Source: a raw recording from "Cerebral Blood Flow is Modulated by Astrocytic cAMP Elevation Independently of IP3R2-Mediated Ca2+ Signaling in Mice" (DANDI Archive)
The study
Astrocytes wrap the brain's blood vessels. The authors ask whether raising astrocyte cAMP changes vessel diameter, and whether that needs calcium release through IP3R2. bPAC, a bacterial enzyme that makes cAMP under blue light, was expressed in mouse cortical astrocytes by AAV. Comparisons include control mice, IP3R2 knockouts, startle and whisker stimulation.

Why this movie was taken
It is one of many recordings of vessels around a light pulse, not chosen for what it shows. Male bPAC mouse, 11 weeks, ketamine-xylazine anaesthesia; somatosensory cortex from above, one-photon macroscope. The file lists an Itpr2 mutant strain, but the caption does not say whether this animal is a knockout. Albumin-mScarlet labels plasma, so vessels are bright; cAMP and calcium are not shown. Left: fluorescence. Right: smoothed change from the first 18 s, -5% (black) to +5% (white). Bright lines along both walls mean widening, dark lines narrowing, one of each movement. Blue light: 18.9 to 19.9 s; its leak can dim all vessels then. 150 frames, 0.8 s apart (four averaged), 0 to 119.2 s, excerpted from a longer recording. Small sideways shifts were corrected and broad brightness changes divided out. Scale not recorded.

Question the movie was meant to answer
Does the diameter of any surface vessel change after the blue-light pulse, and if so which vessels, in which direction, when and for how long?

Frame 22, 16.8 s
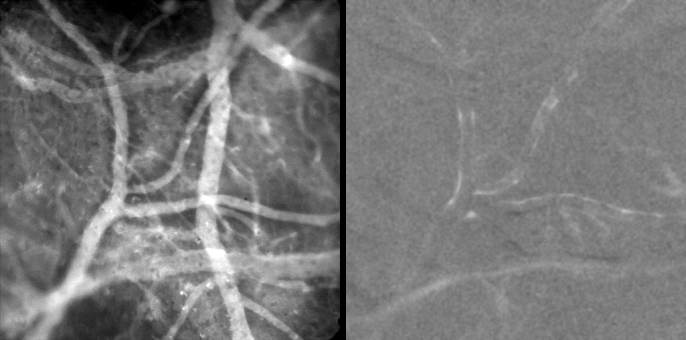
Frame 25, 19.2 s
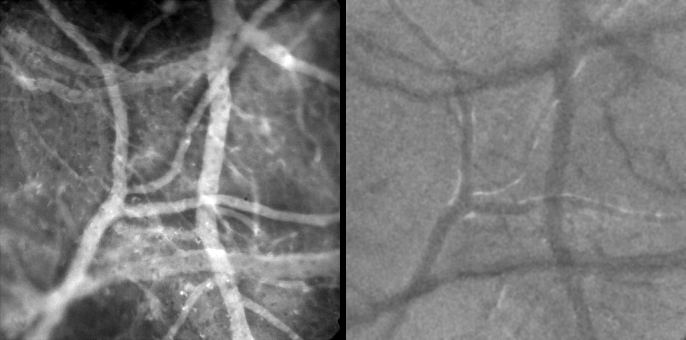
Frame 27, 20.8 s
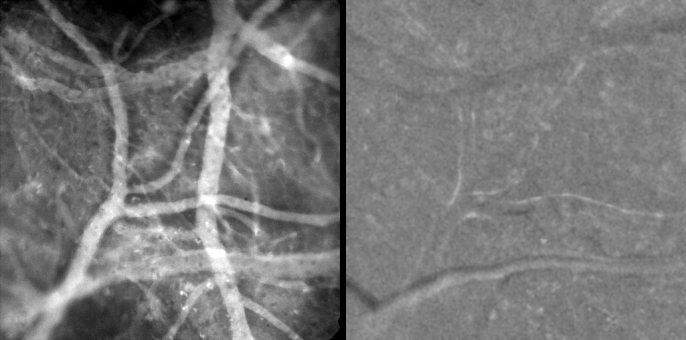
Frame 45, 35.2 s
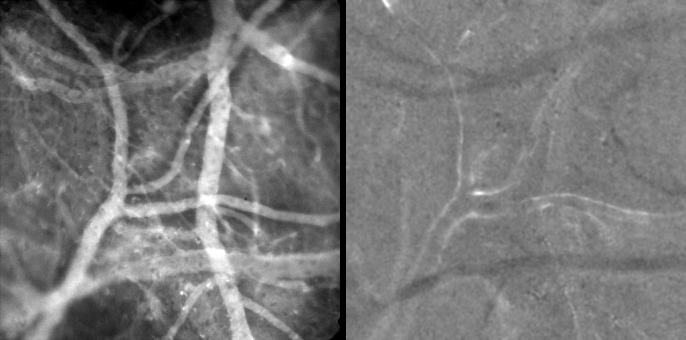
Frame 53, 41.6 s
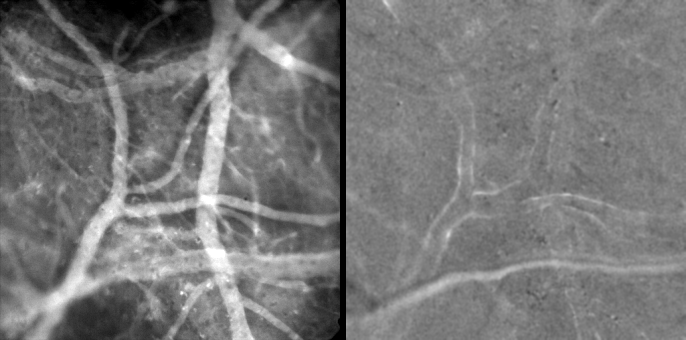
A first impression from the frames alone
The trunk below the junction joins the dilation only after the light. At 16.8 s paired edges mark the upper left trunk and curved branch but not the trunk below the junction. From 33.6 to about 50 s that lower segment has clear bright lines along both walls, about 3% wider by the notes. The two episodes have similar network size but different membership. Known physiology allows relaxation to travel along endothelium into parent arteries, and blue light can also act directly on arteries. Recruitment of the larger segment may therefore be a better marker of an evoked response than amplitude (inference).

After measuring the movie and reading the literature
Larger artery joins brief dilations weakly, long ones more
In one recording from an anaesthetised mouse, the larger artery beyond a fork widened only slightly in a dilation already under way when a blue-light pulse came, and strongly in a longer one about 15 s later, but it also moved clearly in both later light-free changes measured, so its joining in cannot by itself identify a response to light.

Tests the marker idea needs, and lacks: events matched for branch amplitude and duration, noise-corrected slopes, well-focused light-only controls and known genotypes. None could be completed here, and the test the first reader proposed as a refutation, light-free recruitment of the trunk, came out against the idea in this movie.

A branching surface artery (judged by its spontaneous diameter changes) was followed around a 1 s blue pulse in a mouse with a light-driven cAMP enzyme in astrocytes. The reader saw the wider trunk beyond the fork quiet in the dilation before light and active in the one after.

The contrast is real but graded. In the one pre-light dilation, branches and upper trunk widen 3.2-4.4% and the lower trunk 1.0%; at 35-45 s it widens 2.5-3.4%, both walls moving outward. The lower/upper ratio is 0.28 [0.13, 0.49] before and 0.90 [0.58, 1.21] after light, or 0.73 with the earlier baseline. Drift and focus change are negligible. The trunk is nevertheless active earlier, by 0.16 px [0.08, 0.21]. The change panel hides this, partly because its 18 s reference includes that dilation.

Over a minute after light, 2 of 2 light-free changes recruit the trunk: a dilation at 0.61 [0.34, 0.92] and a constriction at 0.75 [0.47, 0.96]. A clean switch appears in 0 of 4 other bPAC movies. Against this reading, slopes are higher at 20-60 s than before light in 9 of 11 vessel pairs and than after 60 s in 10 of 11, and in both same-mouse recordings one branch comparison gives higher event ratios after light. Larger, longer changes with less noise could produce this, but a real average tendency is not excluded.

The best account is that a larger artery changes relatively less and later, so brief events reach it less. The ratio rises from 0.54 to 0.80 within the light-associated event, and a lag of about 4 s predicts the weak early response and the later total. It fails for the 84 s dilation and the following constriction, so spatial pattern or starting tone must also vary (inference).

Seen: wall movement. Untested: its cause and whether it is conducted. cAMP was not imaged, and the one control movie is out of focus with about 1% widening in one vessel. The nearest paper opened, PMC12337775, already shows graded spread through surface arteries, decaying towards spontaneous vasomotion; direct blue-light dilation is also published. What is left is one recording's ratio comparison. The source paper was not found; its title reports the blood-flow effect.

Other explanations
(a) Evoked dilations recruit the parent artery more fully. As an on/off switch: under 5%. As an average tendency: about 25%.
For: disjoint pre/post intervals here. In both same-mouse recordings (other field) the trunk/branch-R1 event ratio is higher after light: other6 post 0.83 and 0.88 (distal, proximal trunk), against 0.55 and 0.37 pre-light and 0.46 and 0.61 late; other4 post 0.94 and 1.00, against 0.21 and 0.72 late (from changes).
Against: 84-97 s here; against the diagonal branch in other6 the distal trunk ratio is not raised (0.94 post, 1.08 pre); other4 distal trunk on R1 and other2 lower on middle segment have higher slopes before light. Post-light changes are larger and longer, so noise dilution and duration can produce the same tendency (inference; no matched test was run).

(b) Direct photodilation of smooth muscle. Not excluded as the cause of the post-light dilation; the sole control movie is poor, and one of its vessels widens about 1% after light. PMC5290324 (opened).

(c) The post-light dilation is another spontaneous episode, about 15%. For: similar episodes precede and follow it. Against: 4 of 4 other bPAC movies also dilate after light, though with different onsets (about 5 to 20 s) and, in rec_16130144, after a narrowing.

(d) Motion, focus or display, under 5% for the displacement result. The display does bias the impression: the 18 s reference includes the first dilation, so the panel understates it. Four-frame averaging (0.8 s) cannot make changes lasting many seconds; there is no depth projection. The excerpt leaves only one pre-light dilation.

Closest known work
Nearest: PMC12337775 (opened at passages). In awake mice, evoked dilation spreads over 1 mm through surface arteries by endothelial gap junctions and decays with distance towards the size of spontaneous vasomotion. Same: graded recruitment of the arterial network, set against spontaneous vasomotion. Differs: neural activation, awake, many animals. Left as new here: only a single-recording comparison of parent/branch ratio between spontaneous and astrocyte-bPAC light-associated events.

PMC7481125 (opened at passages): retrograde dilation from branches to pial artery after sensory stimulation. Differs: much faster; no astrocyte cAMP.

PMC5290324 (opened at passages): blue light alone dilates surface arterioles but not veins in naive mice. No segment comparison seen in the passages read.

PMC10487464 (opened at passages): similar albumin-mScarlet thinned-skull macroscopy, with arterioles recognised partly by spontaneous diameter dynamics; Gq-opsin in astrocytes gave no diameter change. Differs: Gq, not cAMP.

PMC6286957 (opened, only methods and references returned): by its abstract, gap junctions contribute differently in pial and penetrating arteries.

PMC4468581 (not opened; abstract only): astrocyte ChR2 light raises cortical blood flow.

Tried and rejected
- Single-gain model: overpredicts the pre-light trunk change (2.28 against 0.98), so incomplete.
- Pure low-pass model: fits pre-light and the post-light total but fails at 84-97 s and on the 24-28 to 35-45 s rise.
- Focus and drift: excluded.
- Large bright vertical vessel: changes about 1% or less in almost all frames, so the method does not impose the arterial pattern on every vessel; likely a vein, unproven.
- Control movie (other5): defocused, one vessel about 1% wider after light, so weak as a negative.
- Not run: many trials matched for branch amplitude and duration; noise-corrected slopes; light in well-focused controls. Not testable: identified IP3R2 knockouts (genotype not given).

